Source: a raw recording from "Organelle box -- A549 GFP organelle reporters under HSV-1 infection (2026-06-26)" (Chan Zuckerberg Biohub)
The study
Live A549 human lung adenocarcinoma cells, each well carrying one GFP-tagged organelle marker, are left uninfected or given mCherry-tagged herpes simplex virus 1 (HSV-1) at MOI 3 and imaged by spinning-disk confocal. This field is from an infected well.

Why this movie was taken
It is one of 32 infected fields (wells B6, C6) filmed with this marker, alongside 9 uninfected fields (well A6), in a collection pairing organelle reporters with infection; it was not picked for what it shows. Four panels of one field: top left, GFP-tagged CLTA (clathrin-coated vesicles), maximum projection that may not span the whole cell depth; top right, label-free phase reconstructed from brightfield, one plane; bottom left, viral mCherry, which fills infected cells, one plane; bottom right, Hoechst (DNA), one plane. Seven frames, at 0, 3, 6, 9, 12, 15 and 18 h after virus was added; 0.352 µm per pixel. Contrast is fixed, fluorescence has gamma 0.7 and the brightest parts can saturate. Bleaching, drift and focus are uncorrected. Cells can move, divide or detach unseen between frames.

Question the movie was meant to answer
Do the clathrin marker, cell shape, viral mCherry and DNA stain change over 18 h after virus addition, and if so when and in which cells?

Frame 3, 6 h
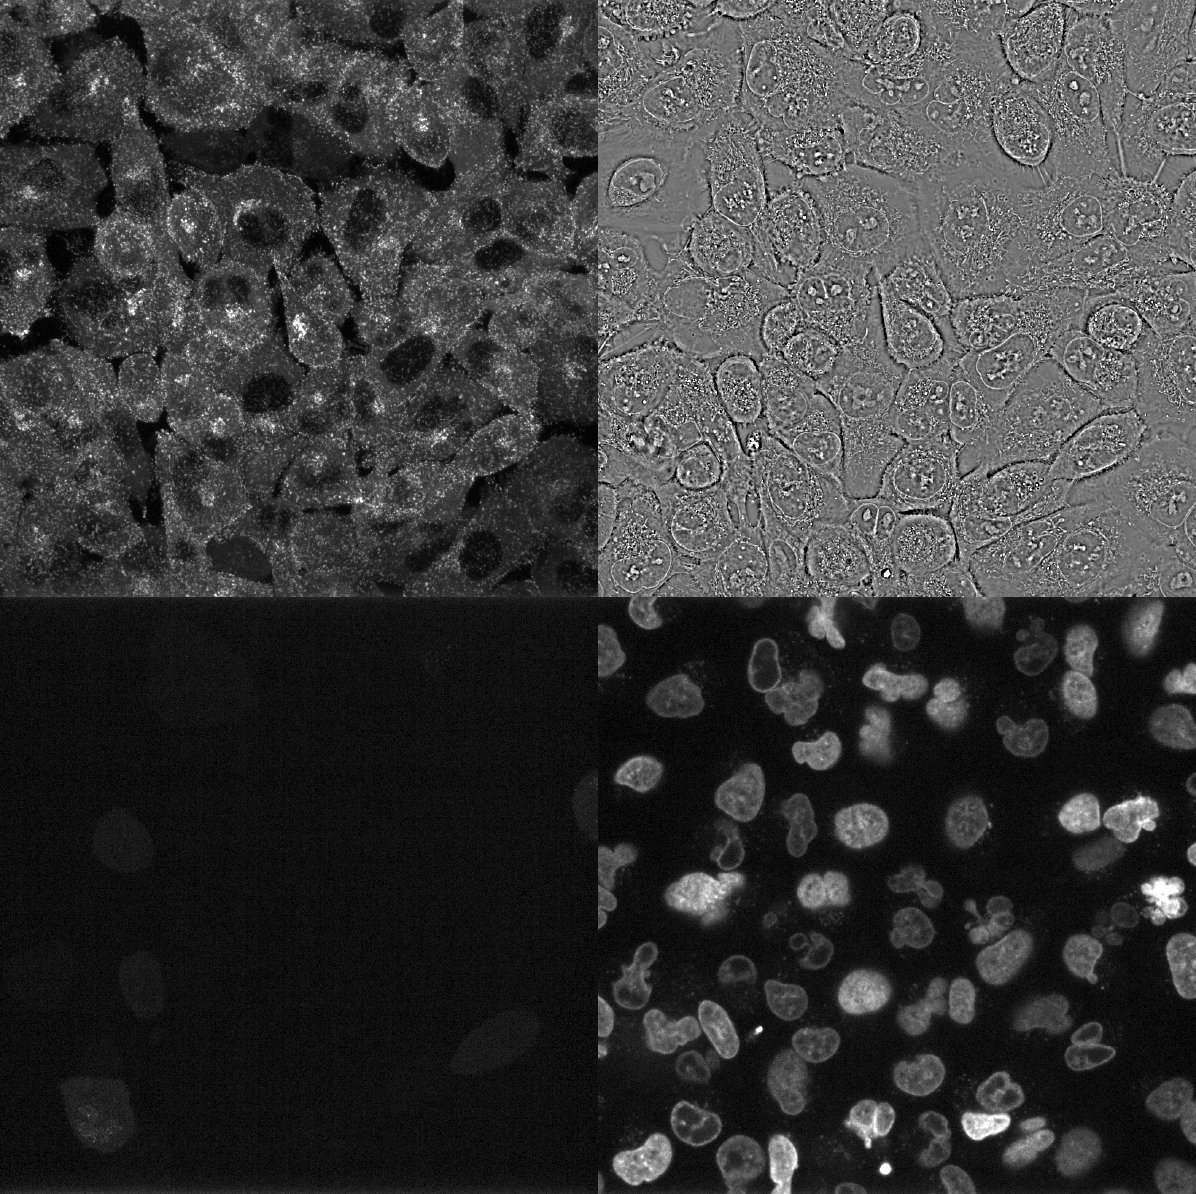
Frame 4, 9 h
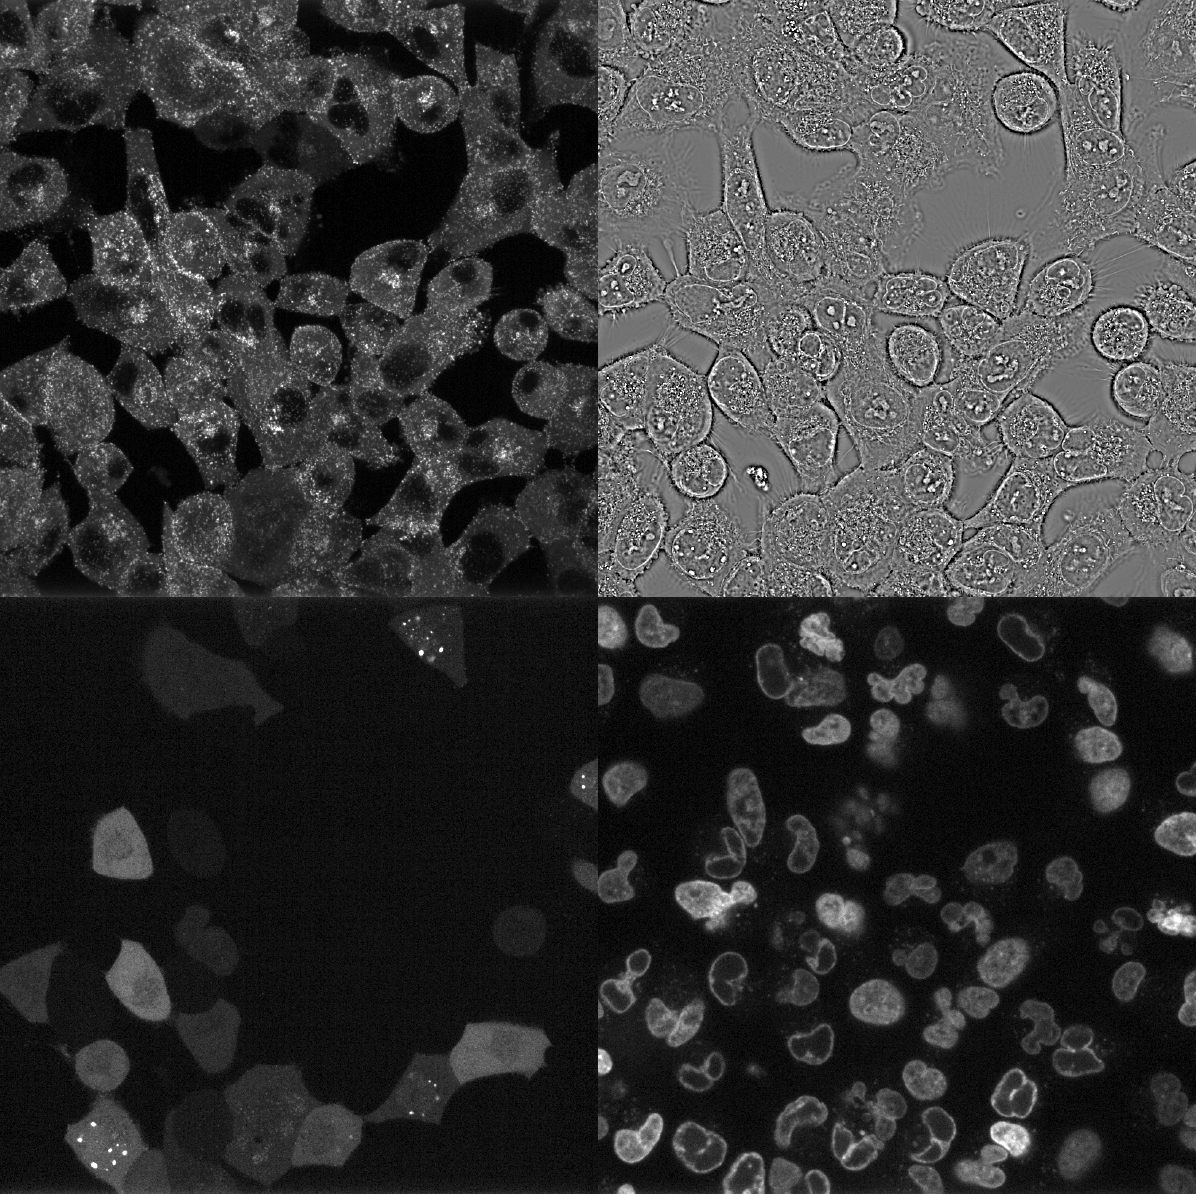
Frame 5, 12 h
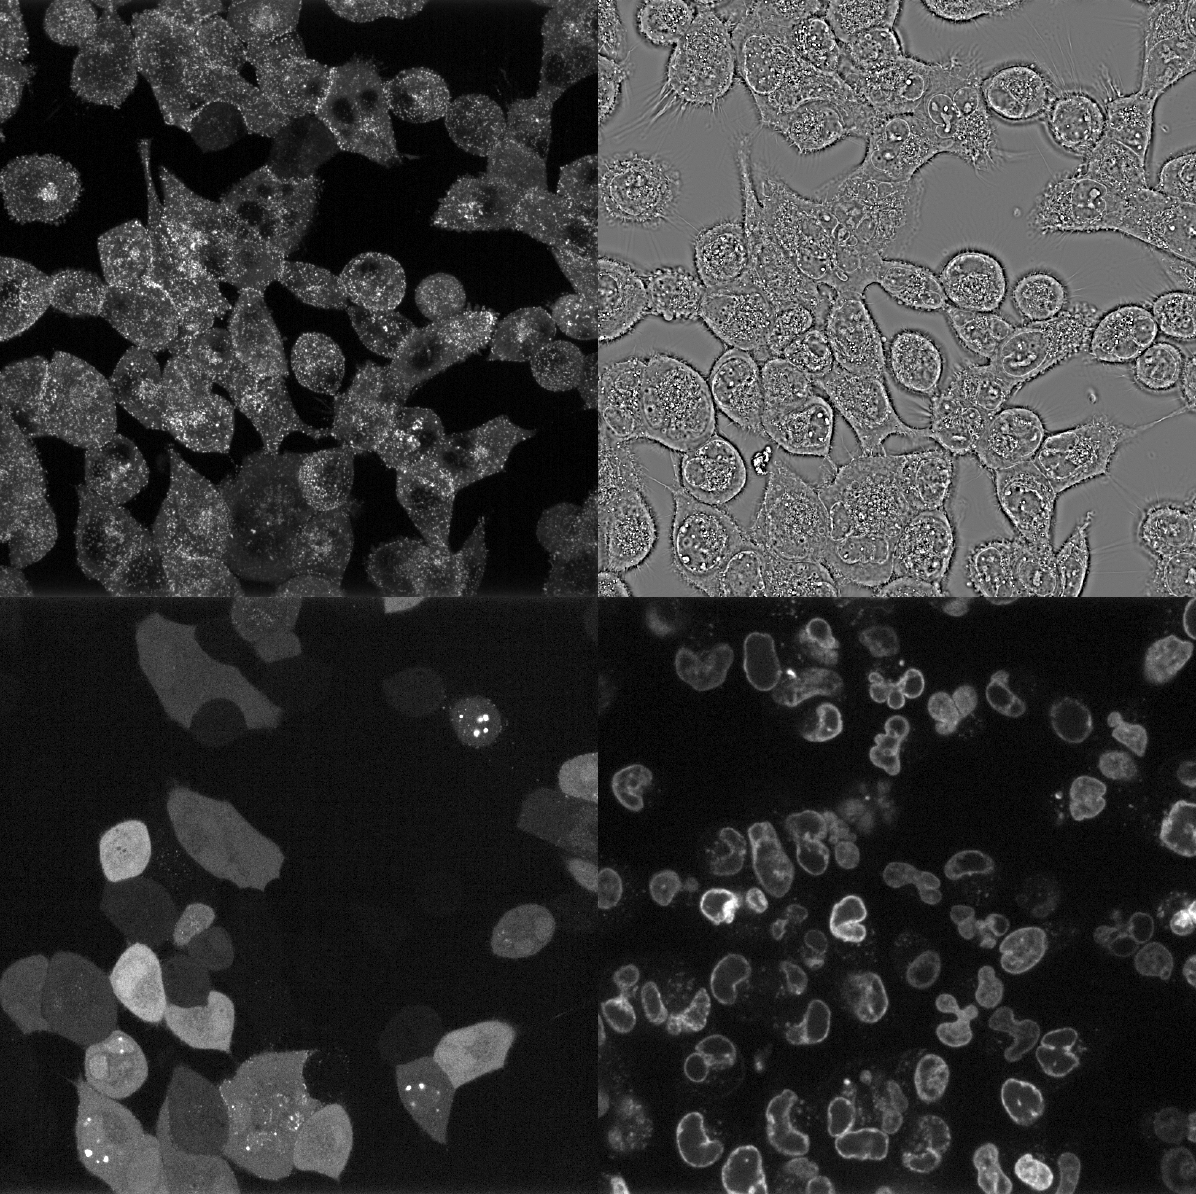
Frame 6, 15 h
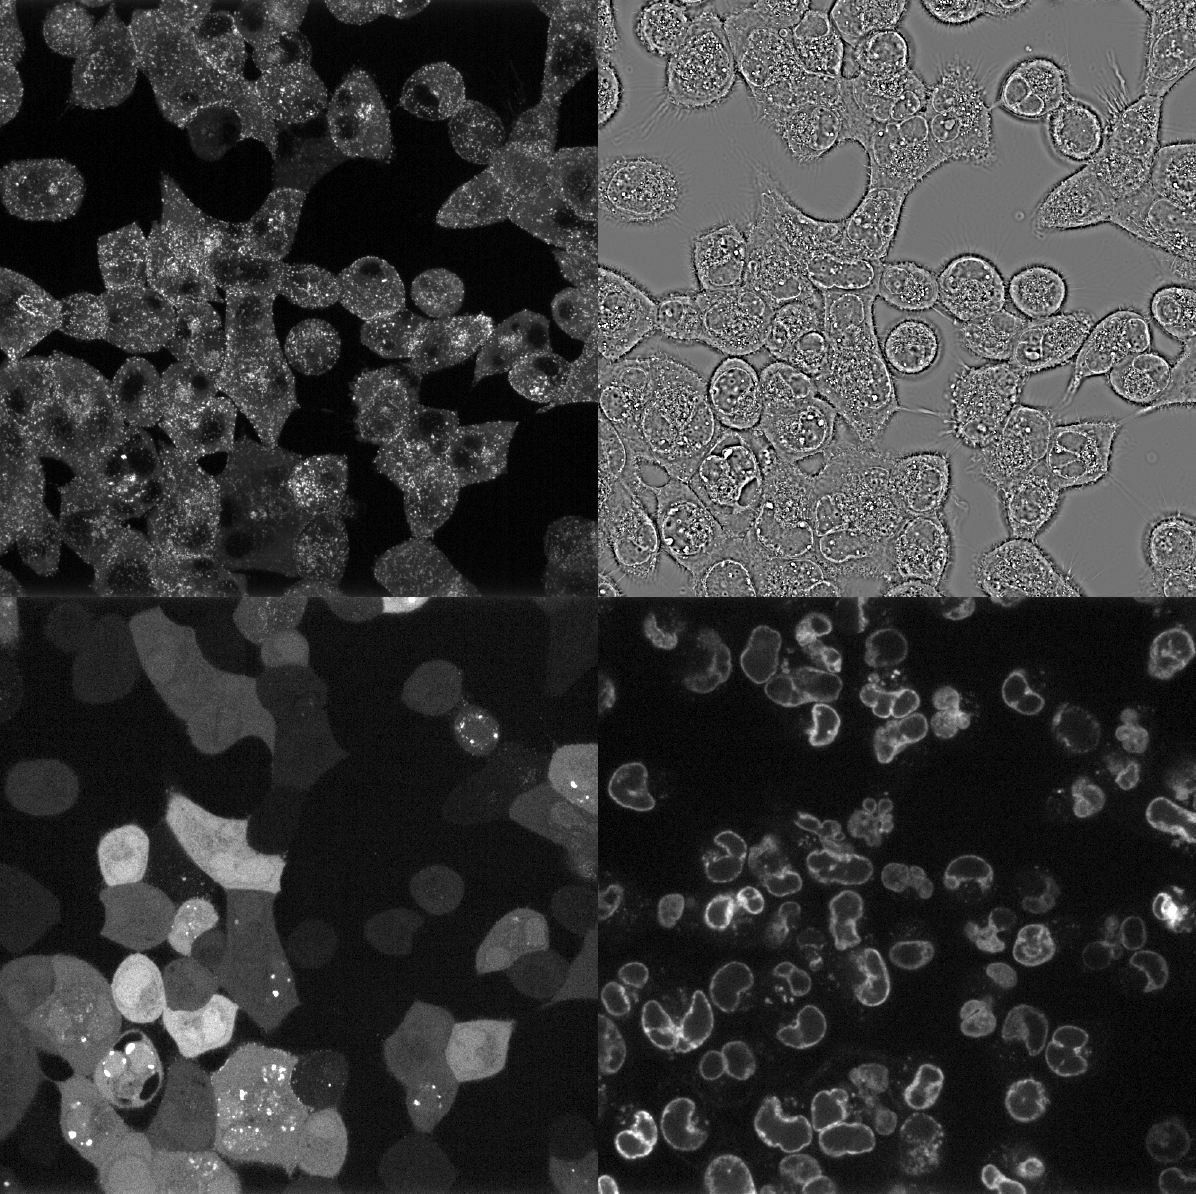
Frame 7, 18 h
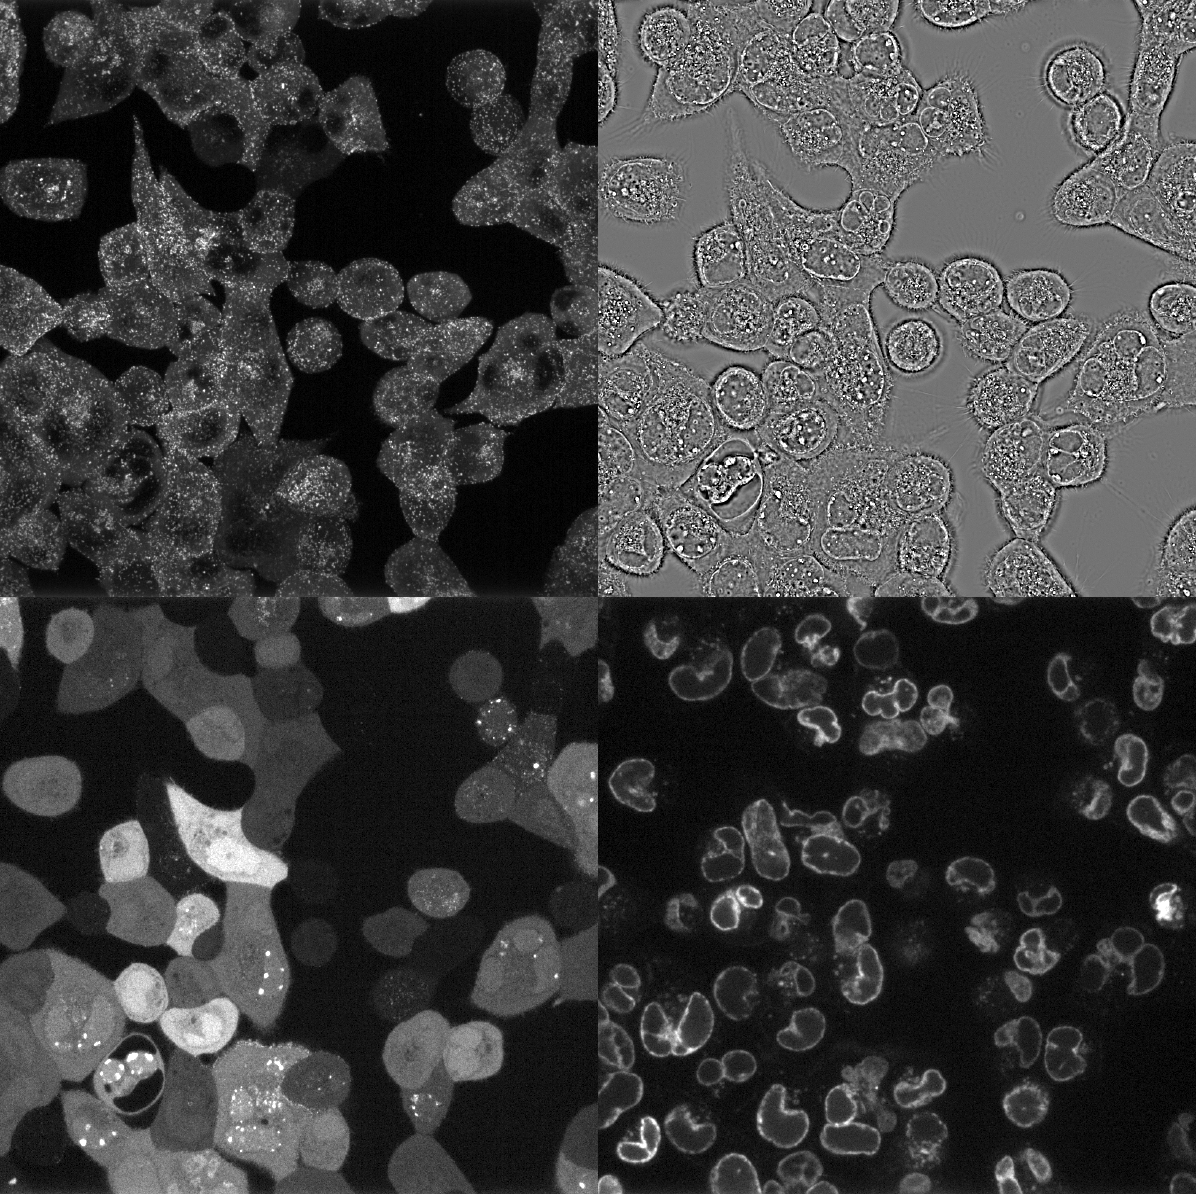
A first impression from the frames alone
A round infected cell becomes nested: its bright contents shrink inside a fluid-filled shell. Frames: the cell is a simple mCherry-positive disc at 9 h. At 12 h it shows a ring-like inner contour with a brighter crescent. At 15 h it holds mCherry-free vacuoles and bright bodies. At 18 h bright contents around two nuclear lobes sit in a dark space within a thin rim. Inference: an inner contour as early as 12 h would fit a cell enclosed by a neighbour that is then degraded (entosis-like). Vacuole swelling and fusion before death, or a nuclear outline misread at 12 h, fit as well. Enclosure would matter because an infected cell would be delivering its viral contents into another cell.

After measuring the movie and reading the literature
Infected cell balloons with fluid, probably not nested
One herpes-infected lung cell develops two large fluid-filled spaces between 12 and 18 h, which makes it look like a cell inside a cell, but most of the evidence fits a single swelling cell better.

What could not be tested comes first: there is no membrane or fluid-phase marker, mCherry and Hoechst are single planes, and frames are 3 h apart. Membrane continuity, vacuole origin, cell death and an out-of-plane host nucleus therefore stay open, and everything below concerns one cell.

The change itself is real. A rounded infected A549 cell is a plain disc at 9 h and by 18 h looks like a bright body hung in fluid inside a thin shell. In the imaged plane it grows from 277 to 543 µm², while clear spaces cover 0, 58 and 181 µm² at 12, 15 and 18 h. They are dark for mCherry and CLTA and smooth in phase. 'Contents shrink' holds only for 15-18 h (453 to 362 µm²), and a single plane could exaggerate it. The CLTA projection stacks overlying cells, so it cannot show which cell owns the rim; the nested look itself does not depend on it, because single-plane mCherry and phase show it.

The early cue for enclosure is a misreading. The 12 h inner contour is two nuclear lobes, ringed by Hoechst and already present in the 9 h disc.

Later frames lean towards one cell. No nucleus is seen in the shell in 4 of 4 frames, and no neighbour disappears into the object. Shell and inner cytoplasm match in mCherry at 18 h (405 vs 433), whereas only 2 of 58 other samples lie within 15% of the shell. In 5 of 8 line profiles no dark gap parts body from shell; 3 cross a small dark space.

Some measurements go the other way. At 15 h the inner organelle-rich cytoplasm is dimmer than the shell (middle ratio about 0.71; 5th percentile elsewhere 0.77, n=92), and shallow mCherry dips lie on the boundary; two pressed cells could give both. One neighbour is brighter than the shell. I lowered my confidence accordingly.

Best explanation, inferred: giant vacuolation of one infected cell (about 80%); entosis about 13%. In three other infected fields no equal was found, but one cell in another well has smaller clear vacuoles that change from 9 to 18 h. None was seen in two uninfected fields, by eye. One extreme and one mild case do not establish a link to infection.

Nearest opened paper: fluid vacuolation in drug-treated A549 (PMC9267113). Entosis in monolayers shows a crescent-shaped host nucleus (PMC5624876), absent here. At most this is one new example of a known kind; the archive's full phase and GFP stacks would be the cheapest test.

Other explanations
1) Entosis or another cell-in-cell event (about 13%). For: 18 h look; body smaller by about 20% from 15 to 18 h; the 15 h shell/inner mCherry difference; boundary dips. Against: no host nucleus seen, similar mCherry at 18 h, both lobes in one exposed disc at 9 h, no neighbour lost. An out-of-plane host nucleus, or enclosure before 9 h by a host of similar mCherry, is not excluded. For comparison, in C_6_1 a dim cell nested in or lying over a brighter one shows a clear mCherry step and a crescent-shaped nucleus at 15-18 h; it may be only overlap. 2) Thin neighbours closing round a shrinking cell, trapping fluid (about 5%). Side neighbours close in by 15 h, but dark gaps remain outside part of the rim. The shell (about 430-450) is brighter than the left, lower and right neighbours (about 155-340 around the object), but a brighter cell lies above (about 490-610), so the shell is not brighter than every neighbour. 3) Imaging artefact (under 2%): phase, mCherry and CLTA agree.

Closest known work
Nearest opened: PMC9267113 (passages), drug-induced methuosis in A549. Same: A549 cells filling with fluid vacuoles. Differs: a drug rather than virus, and macropinosome origin tested there with Lucifer yellow and EIPA, untested here. PMC5624876 (passages), entosis in A431/MCF7 monolayers. Same: rounded body in a large space, later shrinking. Differs: the host nucleus is crescent-shaped and at the edge; none seen here. PMC6249643 (passages), label-free HSV-1 cytopathic effect in HeLa from 8-10 h; no giant vacuoles in the passages returned. PMC6681629 (passages), HSV-1 electron microscopy with virions in small vacuoles, far smaller scale. Not opened, abstracts only: PMC7650553 (SV40 vacuolization) and PMC7212415 (nervous necrosis virus, vacuoles fuse and enlarge). Searches for HSV with cell-in-cell or engulfment found no match, a limited abstract search. Left as new: at most this one extreme example in an HSV-1-infected A549 cell.

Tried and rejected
The enclosed-hole screen in four infected fields found the target's two spaces (positive control) but also many gaps between cells and dim zones, and missed the B_6_2 vacuoles at 18 h, which were found by eye; so 0 of 3 is not a firm rate. Inspected and rejected: B_6_2 (190,131) and main (54,470) are gaps between cells; the B_6_2 hole at about (286,102) at 15 h has granular rather than clear phase. A 15 h 'medium' sample in a check fell inside a cell and is discarded, as are automatic nuclear areas. My earlier wording that the shell is brighter than its neighbours was too broad: a cell above is brighter. The organelle-rich/smooth mCherry control used phase-texture quartiles in perinuclear rings, not the same hand-picked spots as the target, so the comparison is approximate.

